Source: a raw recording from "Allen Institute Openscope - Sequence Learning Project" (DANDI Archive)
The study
Head-fixed mice on a running wheel passively watch three 2 s natural movie clips (A, B, C) while two-photon microscopy images four visual cortical areas at two depths each. It asks whether neurons come to predict a learned sequence, and whether this is common to several areas.

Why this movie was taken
One of many recordings before, during and after training; not chosen for its content. Awake male mouse 695164 (139 days, Cux2-CreERT2;Camk2a-tTA;Ai93), lateromedial visual cortex (LM), 247 um deep, 54 min into its first recorded A-B-C training session, in the random-order block after 500 A-B-C repeats. GCaMP6f in upper-layer excitatory neurons brightens when a cell fires. Left: fluorescence. Right: same field, dF/F against each pixel's clip median, black 0% to white +61%. 142 frames, 0-59.32 s, about 0.42 s apart, 4 raw frames averaged each; 1.2 um pixels; smoothed, motion-corrected by the authors; flickering speckle is noise. Stimuli from 0.8 s, a new one about every 2 s (g = grey): A A g C g A g B A g C g C B g C B B B A B B B C g g g B B B. Running (3 s means): 0 until 24 s, then 3, 26, 39, 56, 50, 28 cm/s to 42 s; 0 to 51 s; then 46, 33, 14.

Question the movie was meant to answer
Do cells in this field change in brightness, which ones and when, and is there any relation to clips, grey screen or running?

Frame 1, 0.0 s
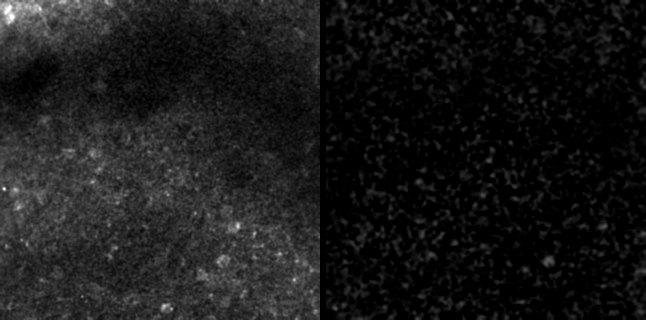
Excitatory pyramidal neurons of layer 2/3 in area LM, a higher visual area fed largely by primary visual cortex, are being read out here through their calcium. When such a cell fires, voltage-gated channels admit calcium, GCaMP6f binds it and brightens within tens to hundreds of milliseconds, then fades over about a second as calcium is cleared. Upper-layer cells usually fire sparsely, and their responses depend on the image, recurrent and inhibitory input, and arousal, which often rises with running. After 500 A-B-C repeats, random order tests whether cells follow a clip itself, its context or the animal's state.

At this moment the network is quiet: the mouse is still and the first listed stimulus is 0.8 s away. A few somata stand out from a haze of neuropil (dendrites and axons), some as rings because the indicator is largely excluded from the nucleus. One such ring-shaped cell, in the group of brighter somata, is also modestly above its own median, so it is probably active or still clearing calcium from recent spikes. The other bright somata show little or no clear rise, so their brightness reflects resting calcium or indicator level. The broad dark band is probably the shadow of an overlying blood vessel, where activity will be harder to detect.

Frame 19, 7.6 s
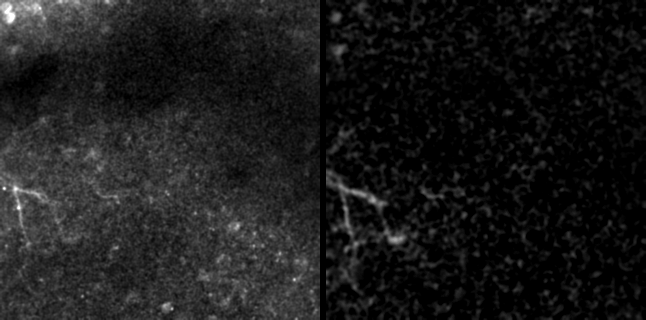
Activity stays sparse, with one or a few cells firing at a time while the mouse stands still, so running cannot explain these events. A soma in the corner of the field is already rising in grey and peaks at 0.8 s, as A begins, so A is not its trigger. A ring-shaped soma at the edge of the vessel shadow then brightens about 0.5 s into the first A, by roughly a quarter, and again by nearly as much 0.6 s into the second. The matching delay makes an A response plausible. The corner soma passes +61% by 5.5 s, about 0.7 s into grey, holds that level to 6.7 s and is fading by 7.6 s. That could be spontaneous, or a response to the clip ending.

About 0.8 s into C, calcium rises together along several branches of a neuron reaching in from the field's edge. These are existing processes, probably dendrites, lit by back-propagating spikes or a regenerative dendritic calcium event. A compact patch near one branch end lights one step earlier, at 7.2 s, so it may be a separate cell or the place where the event became visible first. A soma between the corner cell and the vessel shadow also rises modestly. The ring-shaped cell active at the start has returned to baseline. One presentation cannot show tuning to C.

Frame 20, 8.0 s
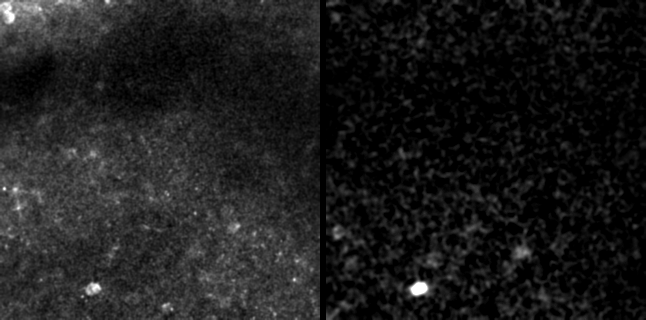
Activity passes from the branched neuron to a different cell about 1.2 s into C. A compact soma well away from the branches goes from barely visible to beyond +61% within one 0.42 s step, which most likely reflects a burst of spikes. Two or three other soma-sized spots, one ring-shaped near the field's edge, rise only faintly, so their firing is uncertain.

The branches have lost nearly all their signal over the same step, leaving small bright points around the branch junction. Thin dendrites clear calcium quickly, and GCaMP6f can lose most of a brief signal in this time, so the event was probably short. A focus shift is less likely, because bright somata and puncta elsewhere persist. The patch at the branch end has faded too, but it lit one step before the branches, so whether it belongs to the same arbor is open.

The mouse is still, so running does not explain the burst. Both events fall within C but may be spontaneous; later C presentations will test this.

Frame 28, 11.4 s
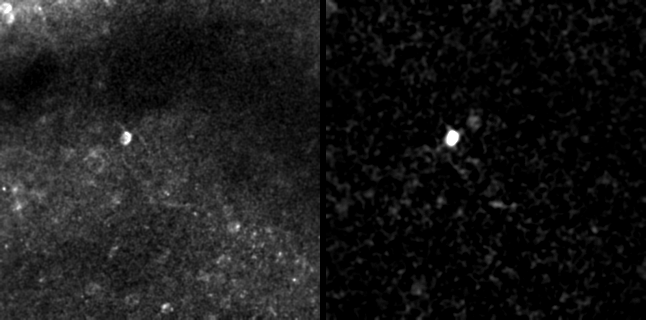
Firing returns to a cell that was active in C, then shifts to another soma early in A. The compact soma loses its calcium signal by 9.3 s, rises again at 10.1 s, about 1.3 s into grey, is strong at 10.5-10.9 s, and has nearly faded by 11.4 s. Because this rise began during grey, C is not required to drive the cell. Spontaneous bursting is plausible, though a delayed response to C ending remains possible.

At the vessel-shadow edge, a soma is a faint ring near A onset and passes +61% about 0.6 s into A, probably through several spikes. Thin processes at the soma carry a weaker rise, consistent with spikes invading its dendrites. This is the same ring-shaped cell that rose 0.5-0.6 s into each of the two earlier As, so it has now followed all three A onsets at a similar delay and been quiet in between. The size differs, about a quarter to a fifth before and much more now, which suggests a true A response with variable gain. A separate short neurite also brightens. The mouse is still, so running cannot explain either burst.

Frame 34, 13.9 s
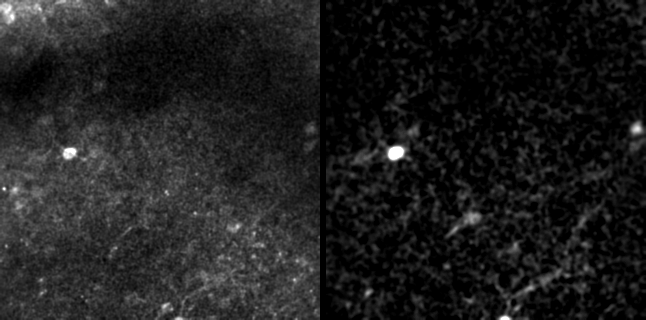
Several cells now become active close together in grey, after the network had fallen almost silent late in A. The vessel-edge soma stays strong to 11.8 s, drops sharply by 12.2 s and is near baseline at 12.6 s, just before A ends. Its firing was therefore confined to the early part of the clip, and calcium was cleared within about a second.

Grey begins at 12.8 s. A short process brightens by 13.0 s, then a different soma passes +61% at 13.5 s, with faint neurites beside it. By 13.9 s a soma at the field's lower edge is strongly active and its branching processes carry a weaker rise, consistent with spikes invading dendrites. Another edge soma and a separate neurite with a patch at its end also brighten, and the surrounding neuropil rises slightly.

This near-coincidence suggests shared input, perhaps a response to A ending or a spontaneous network event. One transition cannot separate these. The mouse is still, so running is not needed.

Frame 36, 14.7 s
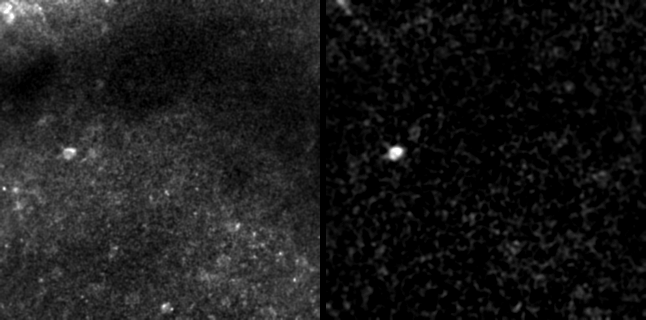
The shared burst collapses within the same grey period, leaving one cell strongly active. By 14.3 s the lower-edge soma has lost about half its calcium signal and its branches most of theirs; the separate neurite and its end patch are back near baseline, and the surrounding neuropil falls too. The pair of edge somata fades more gradually and is near baseline by 14.7 s. Such a brief event fits a short volley of spikes across several cells rather than a lasting change in state.

The soma that passed +61% earlier in this grey dims only slightly and is still strong at 14.7 s. It probably kept firing, or took up more calcium in a larger burst. A ring-shaped soma in the lower field, faintly raised at 13.9 s, is a little brighter at 14.3 s and nearly gone one step later, so it may have joined the volley weakly.

B has not quite started and the mouse is still, so neither B onset nor running explains the persistent signal. Spontaneous firing and a response to A ending both remain possible.

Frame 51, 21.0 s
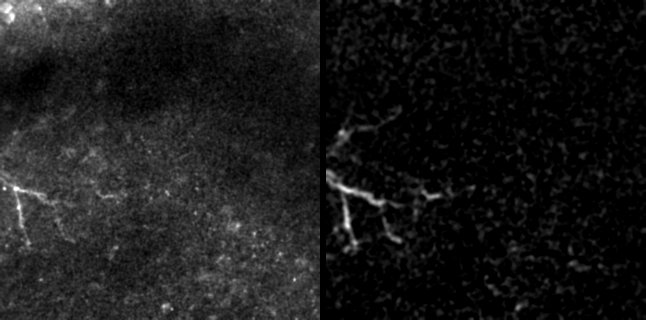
Two earlier patterns return in this interval: the A response, and the group that fired in grey after A. A soma at the field's edge fires first, 0.2 s into B. The soma still strong before B is silent by 16.0 s, and the lower-edge soma and its process rise at 16.8 s, at the change from B to A. By 17.2 s, about 0.3 s into A, the vessel-edge soma rises by about a quarter, so it has now followed all four A onsets.

When A gives way to grey at 18.9 s, the pre-B soma fires again within 0.5 s, peaks at 19.8 s near its earlier level, and fades at 20.2 s. The lower-edge soma and two lower-field somata from the earlier volley rise with it. This repeat of much of the same group after A suggests shared input at a clip's end, or cells that are wired together. The grey after the first A pair, at 4.8 s, did not recruit it.

By 21.0 s calcium fills several branches entering from the field's edge, the arbor that lit in the first C. Such a joint rise suggests back-propagating spikes or a regenerative dendritic event. It comes within about 0.2 s of C onset, and a trace is already present in grey, so spontaneous firing remains plausible. The mouse is still throughout.

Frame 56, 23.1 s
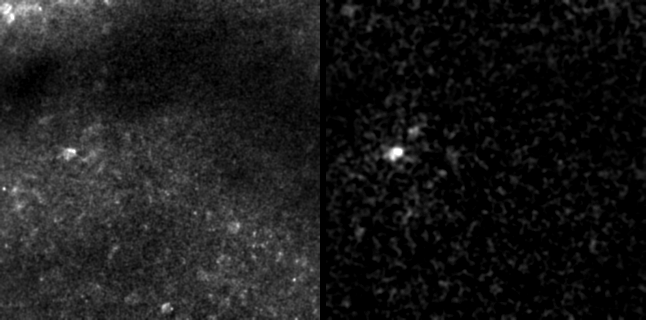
The branched neuron completes a longer event than in the first C, and firing then passes to a nearby soma as grey begins. Calcium in the branches is still high or slightly higher at 21.5 s, drops sharply by 21.9 s and is gone by 22.7 s. This longer plateau probably means more spikes or a longer regenerative event. The branch-end patch and a short zigzag neurite follow much the same time course, so both probably belong to this arbor, though a co-active cell could explain either. The soma between the corner cell and the vessel shadow also rises 0.6 s into C, as it did 0.8 s into the first C. Arbor and soma have thus each been active in both Cs.

The field is then nearly silent late in C. At 23.1 s, about 0.3 s into grey, the soma that fired in the two preceding greys passes +61% within one step, and the same faint neighbour rises beside it. This is its third strong event, each within about 0.7 s of a clip giving way to grey, this time after C rather than A. A response to clip offset, or to the grey screen itself, is now more likely than coincidence, although two earlier greys left it silent. The mouse is still, so running is not needed.

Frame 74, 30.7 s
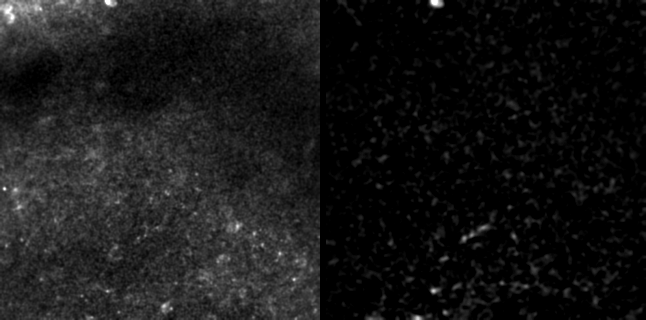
The network stays sparse as the mouse goes from still to running, with no broad rise in somatic firing. The soma that fired as grey began stays beyond +61% to 24.4 s and falls as C starts. It flickers up once more late in C, at 26.5 s. The lower-edge soma is active alongside it at 24.0-24.4 s, as in the two earlier greys, so this partnership recurs in grey before running begins.

The soma between the corner cell and the vessel shadow rises 0.3-0.8 s into C, its third C in three at a similar delay, and it has been silent at other times. The branched neuron shows no clear joint signal in this C, so its link to the clip is less reliable than this soma's. Diffuse neuropil rises weakly from late C into B as running builds, then falls by 29.4 s in grey, so clip and arousal cannot be separated.

As grey starts at 29.0 s the compact lower-field soma flashes for one step. A soma at the upper border rises with it, stays beyond +61% to 30.3 s and weakens by 30.7 s. It was silent in the earlier greys, when the mouse stood still, so it may need running together with a blank screen. A thin lower-field process, probably a dendrite, brightens at 30.7 s. Bright puncta hold their position and brightness, which makes tissue movement an unlikely cause of the border cell's rise.

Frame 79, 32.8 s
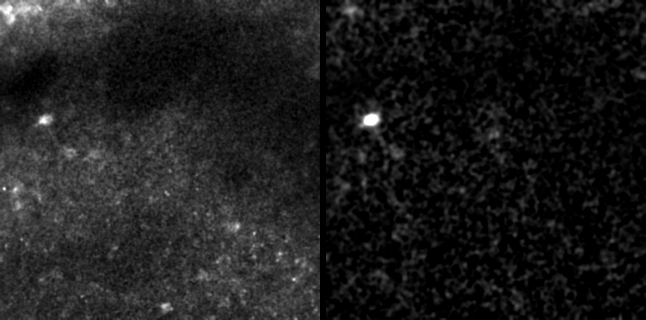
The C-linked soma answers again while the mouse runs at about 39 cm/s, so its response does not depend on standing still. The upper-border soma and the thin process, both active before C, fade by 31.6 s. About 0.7 s into C, the soma between the corner cell and the vessel shadow becomes strongly active, then loses most of its signal over the next two steps, which suggests a short burst. It has now fired 0.6-0.8 s into all four Cs, and this event is the largest, which could reflect higher gain during running.

The branch-end patch rises at 31.1-31.6 s and a lower branch of the arbor faintly at 32.0 s, without the strong joint rise of the first two Cs. The arbor is therefore weakly engaged at best, and its gain varies from C to C. A mid-field soma rises and is gone by 32.4 s.

At 32.4 s two neighbouring somata brighten: the one that usually fires in grey, and one at the vessel edge. The vessel-edge soma passes +61% by 32.8 s while the other fades. Its rise began late in C, so B onset did not start it. Stable structures elsewhere make spiking likelier than tissue movement. Running may raise excitability, but it is not driving these cells together.

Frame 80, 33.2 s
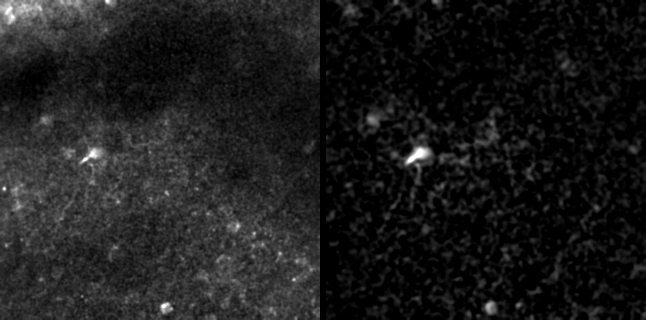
Firing passes from the vessel-edge soma to a neighbouring neuron about 0.3 s into B. The first cell falls from beyond +61% to a weaker signal in one step, so its burst was short and ended around B onset. The second soma, visible before but near its baseline, now passes +61% together with a thick, tapering process. A thinner process running toward the lower field rises only weakly. These are probably its proximal dendrites, filled with calcium as spikes from a burst invade them.

A lower-edge soma also brightens moderately and a spot at the upper border rises slightly, while most cells stay quiet.

The delay fits a visual response to B, but this is the third B and the cell stayed quiet in the first two, which came before running or as it built up. Any B response is therefore conditional, perhaps on running, and the two further B clips that follow directly are a useful test. The handover between neighbours argues against a uniform running effect or tissue movement.

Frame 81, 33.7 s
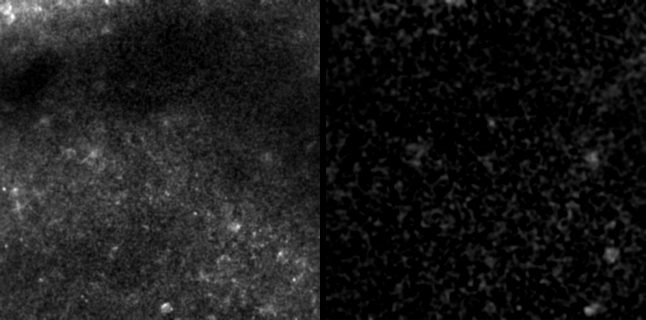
The neuron that burst early in B falls almost silent about 0.8 s into the clip, so its firing did not continue through B. Its soma drops from beyond +61% to a faint residue in one step, and the thick process and thinner dendrite lose their signal completely. Thin dendrites should clear calcium first, but this is a fast fall for a soma filled by a large burst.

The vessel-edge soma and the lower-edge soma return to baseline over the same step, although the latter stays visible at resting brightness. Near one side of the field, three soma-sized spots rise modestly, one of them on the flank of the vessel shadow. Another, in the lower field, also rose modestly about 0.7 s into the first B, so it may respond to a moment in this clip.

Brief spiking is the best explanation for the fall, since stable puncta show that focus held even though running now averages about 56 cm/s. Sustained fast running is not producing sustained firing here.

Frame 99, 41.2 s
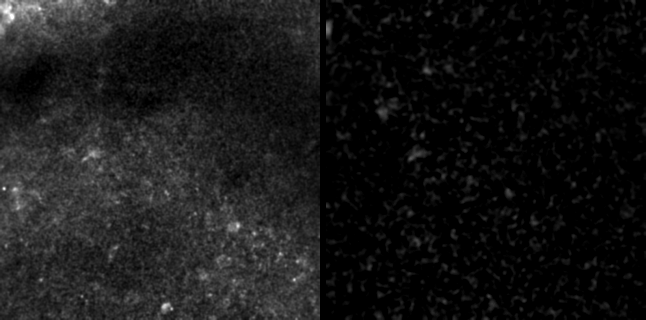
Cells take turns at fixed moments of the clips as B repeats. The soma on the flank of the vessel shadow fires three separate bursts, one per B, peaking 1.2, 0.9 and 1.0 s after onset (34.1, 35.8 and 37.9 s), with a fall near each clip change. It is silent by 1.2 s into A. Others join at their own delays. A thin curved neurite lights 0.4-0.5 s into the second and third Bs. One lower-field soma rises at about 0.9 s in all three, while another joins at 1.0 s in the third. A ring-shaped cell near the lower border fires 1.4 s into the third B. A soma just inside the upper border fires 1.7 and 1.4 s into the second and third. This looks like a sequence of responses to the content of B. Running near 50 cm/s throughout may be raising their gain.

At 39.1 s, 0.2 s into A, the ring-shaped vessel-edge cell passes +61% and fades by 40.8 s. It has now followed all five A onsets, still or running. The lower-edge soma stays active through most of this A, and two further somata take brief turns.

The neuron that burst early in the first B is silent in the second and third and rises only weakly 0.3 s into the current B, so its response is unreliable.

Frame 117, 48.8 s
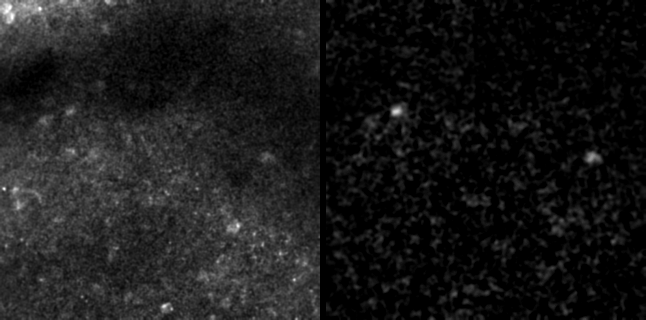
B continues to recruit some of the same cells at similar delays after the mouse stops at about 42 s, so running is not needed for them. The elongated neuron, which burst early in the first fast-running B, gives only weak rises: at the start of the first repeat here and 0.9 s into the second. The lower-field soma that fired 1.0 s into an earlier B rises faintly with it at 43.8 s. The ring-shaped cell near the lower border fires at 44.2 s, 1.3 s into the second B, close to its earlier 1.4 s. The soma just inside the upper border fires at 46.7 s, 1.8 s into the third, again late in the clip. Each cell skips some repeats and varies in size, but its timing within B is kept, which points to clip content with variable gain. The flank soma that burst in every B during fast running is now nearly silent in B, so running or another slow change may gate it. The lower-edge border soma with its dendrites also fires at 46.7 s.

During C, neither the C-linked soma nor the branched neuron responds, the soma's first failure. The flank soma is weakly active 0.6 s into C and stronger at 48.8 s, and another soma near the vessel edge rises sharply just as C gives way to grey. Both probably began during C, so grey onset is an unlikely trigger.

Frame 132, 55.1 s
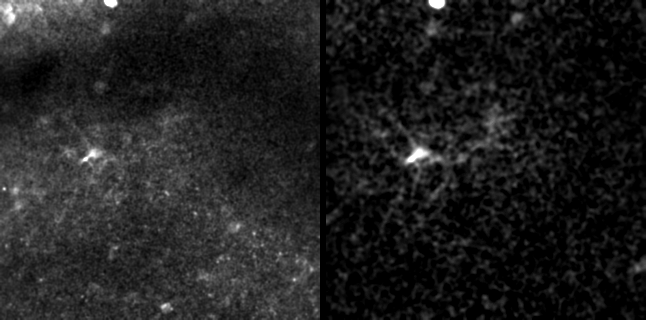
Grey and running together now seem to engage one cell, after the grey-linked soma repeats its pattern. That mid-field soma fires at 49.2 s, 0.3 s into grey after C, and is silent by 50.5 s, with the corner soma active beside it in time. It has fired strongly four times, always within about 0.7 s of a clip giving way to grey while the mouse was still, though it skipped three such transitions. It stays quiet when grey simply follows grey, which favours clip offset over grey itself.

The lower-edge soma begins firing at 50.1 s, before running resumes, dips, then exceeds +61% from 52.2 s and fades by 53.4 s. The upper-border soma starts at about 51 s, as running resumes, and stays beyond +61% into B. This is the cell that fired in the one earlier running grey. It was silent in all the still greys, so it may need running with a blank screen; in V1, locomotion changes grey-screen activity of pyramidal cells in diverse ways [PMC5946730].

At 55.1 s, about 0.2 s into B, calcium fills an elongated soma and its radiating dendrites, and nearby neuropil rises. Running was already fast at 53.0 s without this, so B onset is the likelier trigger. It is the neuron that burst early in B at 33.2 s, which supports a B-onset response, though several Bs between drove it weakly or not at all.

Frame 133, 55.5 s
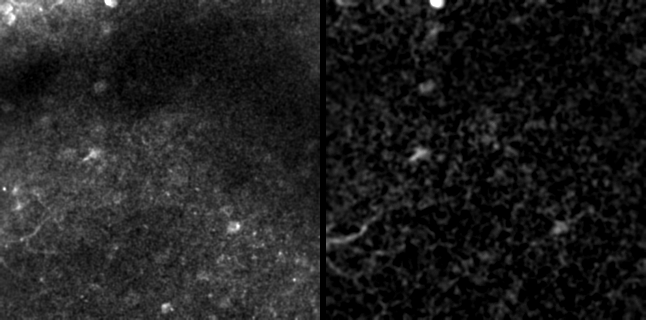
The neuron that fired early in B is already clearing its calcium about 0.6 s into the clip, while other cells take over. Its elongated soma drops from beyond +61% to a moderate signal and its radiating dendrites fall into the background, as expected if thin processes clear calcium faster. The nearby neuropil fades too. This fits a brief burst, with a larger somatic residue than the same neuron left at 33.7 s.

A thin, curving neurite entering from the field's edge brightens along its length in this one step, probably with spikes or a regenerative event in its parent cell. It is a different process from the curved neurite that lit early in two earlier Bs, which lies in another part of the field and stays dark now. A soma in the vessel shadow and another in the lower field rise moderately. The upper-border soma remains strong, so its activity spans grey and B.

The mouse is still running, but resting puncta keep their brightness, so these changes are best read as calcium.

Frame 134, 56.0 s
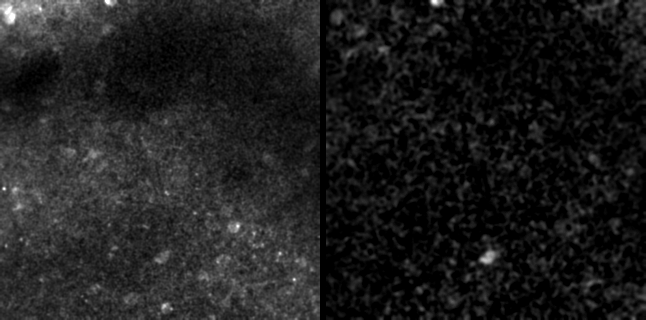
Activity is handed over again about 1.1 s into B: the cells that fired early in the clip fall quiet while one lower-field neuron takes over. Its compact soma goes from background to clearly raised in one step, also becoming visible in the fluorescence itself, as expected from a short spike burst. This is the soma that fired 1.0 s into the third fast-running B and faintly 0.9 s into a later one, so its place in the order of B responses is being repeated. No dendritic signal accompanies it, so the burst may be smaller than the early-B neuron's, or its dendrites may lie outside this plane.

The early-B soma loses its remaining signal, and the curving neurite vanishes along its whole length, so its event probably lasted less than a second. The moderately raised somata in the vessel shadow and lower field also return to baseline. The flank soma rises faintly, near its earlier delay in B. The upper-border soma is still active but dimming, so its long firing is probably ending.

Bright puncta and resting somata keep their brightness and position, which favours calcium clearance over a focus shift.

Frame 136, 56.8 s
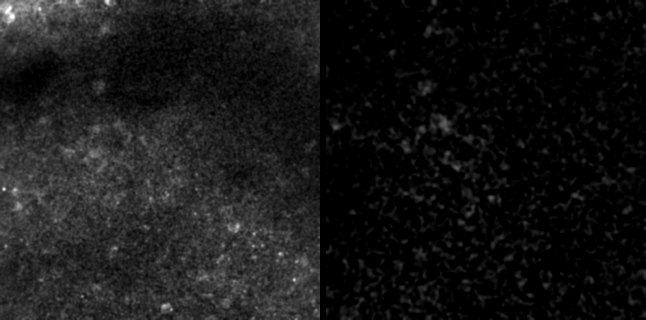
The network falls almost silent as the first B ends, so no cell fires strongly across the change to the second B at about 56.9 s. The lower-field soma that rose at 56.0 s has lost most of its signal one step later, a short burst ending. At 56.4 s, 1.5 s into B, the ring-shaped cell near the lower border and the soma just inside the upper border rise faintly, each close to its usual late moment in this clip. The upper-border cell dims to a trace by 56.4 s and is nearly gone by 56.8 s, ending several seconds of activity that spanned grey and B as running slows. This fits a cell that loses its drive once the grey is over, though slowing is confounded with it.

At 56.8 s a soma in the vessel shadow, a patch just below the shadow and nearby mid-field tissue rise weakly. This may be weak firing, but the second B is only just starting, so its onset is an unlikely cause.

Resting somata and puncta stay within their normal brightness, so these losses reflect calcium clearance rather than a change of focus.

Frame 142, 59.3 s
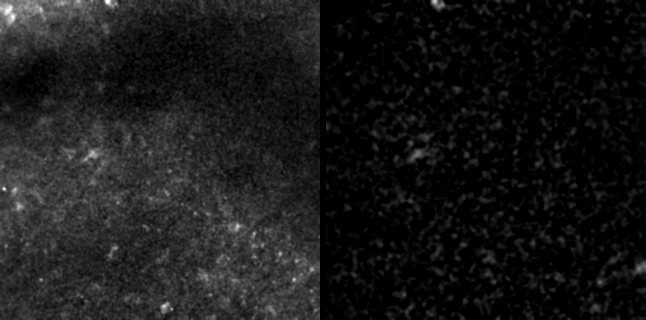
Brief, scattered firing continues through the second B, and some of it keeps the timing seen in earlier Bs. A thin branching neurite in the upper corner lights for one step, 0.3 s into the clip, probably with a short dendritic event. The lower-field soma rises faintly at 58.1 s, 1.2 s into B. The soma just inside the upper border fires at 58.5 s, 1.6 s into B, late in the clip as in most earlier repeats. The early-B neuron does not fire at the start of this B but is moderately raised at 59.3 s, 0.4 s into the third, so its response is real but unreliable.

A lower-field soma flares for one step at 58.9 s, as the third B starts, and was last seen active at 29.0 s in grey, so it has no evident link to the clip. The upper-border soma recovers partly by 58.9-59.3 s, at about half or less of its earlier level, so its activity is not confined to grey.

Overall, individual cells change brightness during clips and grey, still and running, and several do so at a repeatable moment of one clip. The clearest are a cell that followed all five A onsets, one active in four of five Cs, and several with fixed delays in B. Their size varies and they skip trials, and running may modulate some of them.

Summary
Layer 2/3 excitatory neurons in LM fire in brief, sparse bursts. Spikes admit calcium, GCaMP6f brightens, and most signals fade within about a second. Much of this firing is tied to the stimulus. A ring-shaped vessel-edge soma followed all five A onsets by 0.2-0.6 s (1.3, 3.4, 11.4, 17.2, 39.1 s). A soma between the corner cell and the vessel shadow fired 0.6-0.8 s into four of five Cs (7.6, 21.5, 25.7, 31.6 s), and a branched arbor lit strongly in two Cs. B recruited several cells in order: an elongated neuron early (33.2, 55.1 s), lower-field somata at about 1 s, and others at 1.3-1.8 s. A mid-field soma fired strongly only as clips gave way to grey (13.5, 19.4, 23.1, 49.2 s), with partners in three of these. An upper-border soma fired in grey only when the mouse ran. Resting puncta kept their place and brightness, so movement explains little.

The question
Yes: cells change brightness, and several are related to the clips. Across the field, repeats of the same stimulus gave more similar patterns than different stimuli, beyond all shuffles of the labels (p < 0.001). Two other recordings from this mouse and area, made while it stood still, show the same, so running is not the cause. Single-cell links rest on five to eleven repeats and were picked after the fact. The A and C cells are best supported. B cells skipped repeats and varied in size. Running may set gain: the flank soma burst in all three Bs at 34-38 s during fast running and hardly in others, but time is confounded. Running was not needed for the A responses or the late-B ones. Total activity differed little between still and running. Sequence prediction cannot be judged here.

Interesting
1. Cells in B fired at their own delays, from 0.3 to 1.8 s, so together they may mark time within the clip. In V1, natural-movie responses likewise come as episodes fixed in time but variable in gain across weeks [PMC8397750]. I am fairly sure of the timing for the late-B soma just inside the upper border (1.4-1.8 s in six Bs). Hundreds of repeats, with eye tracking and clips played from shifted starts, would separate content from elapsed time.

2. The mid-field soma fired in four of seven clip-to-grey transitions and not when grey followed grey. I am moderately sure this is an offset response. Many transitions with varied clip lengths would test it against the grey screen itself, and against expectation of the next clip.

3. The upper-border soma was active in all three running greys and in none of the still ones, and outlasted grey into the next clip. I am unsure, since there were only two running bouts. Repeated bouts in grey, dark and clips, with pupil tracking, would separate running, arousal and blank screen.

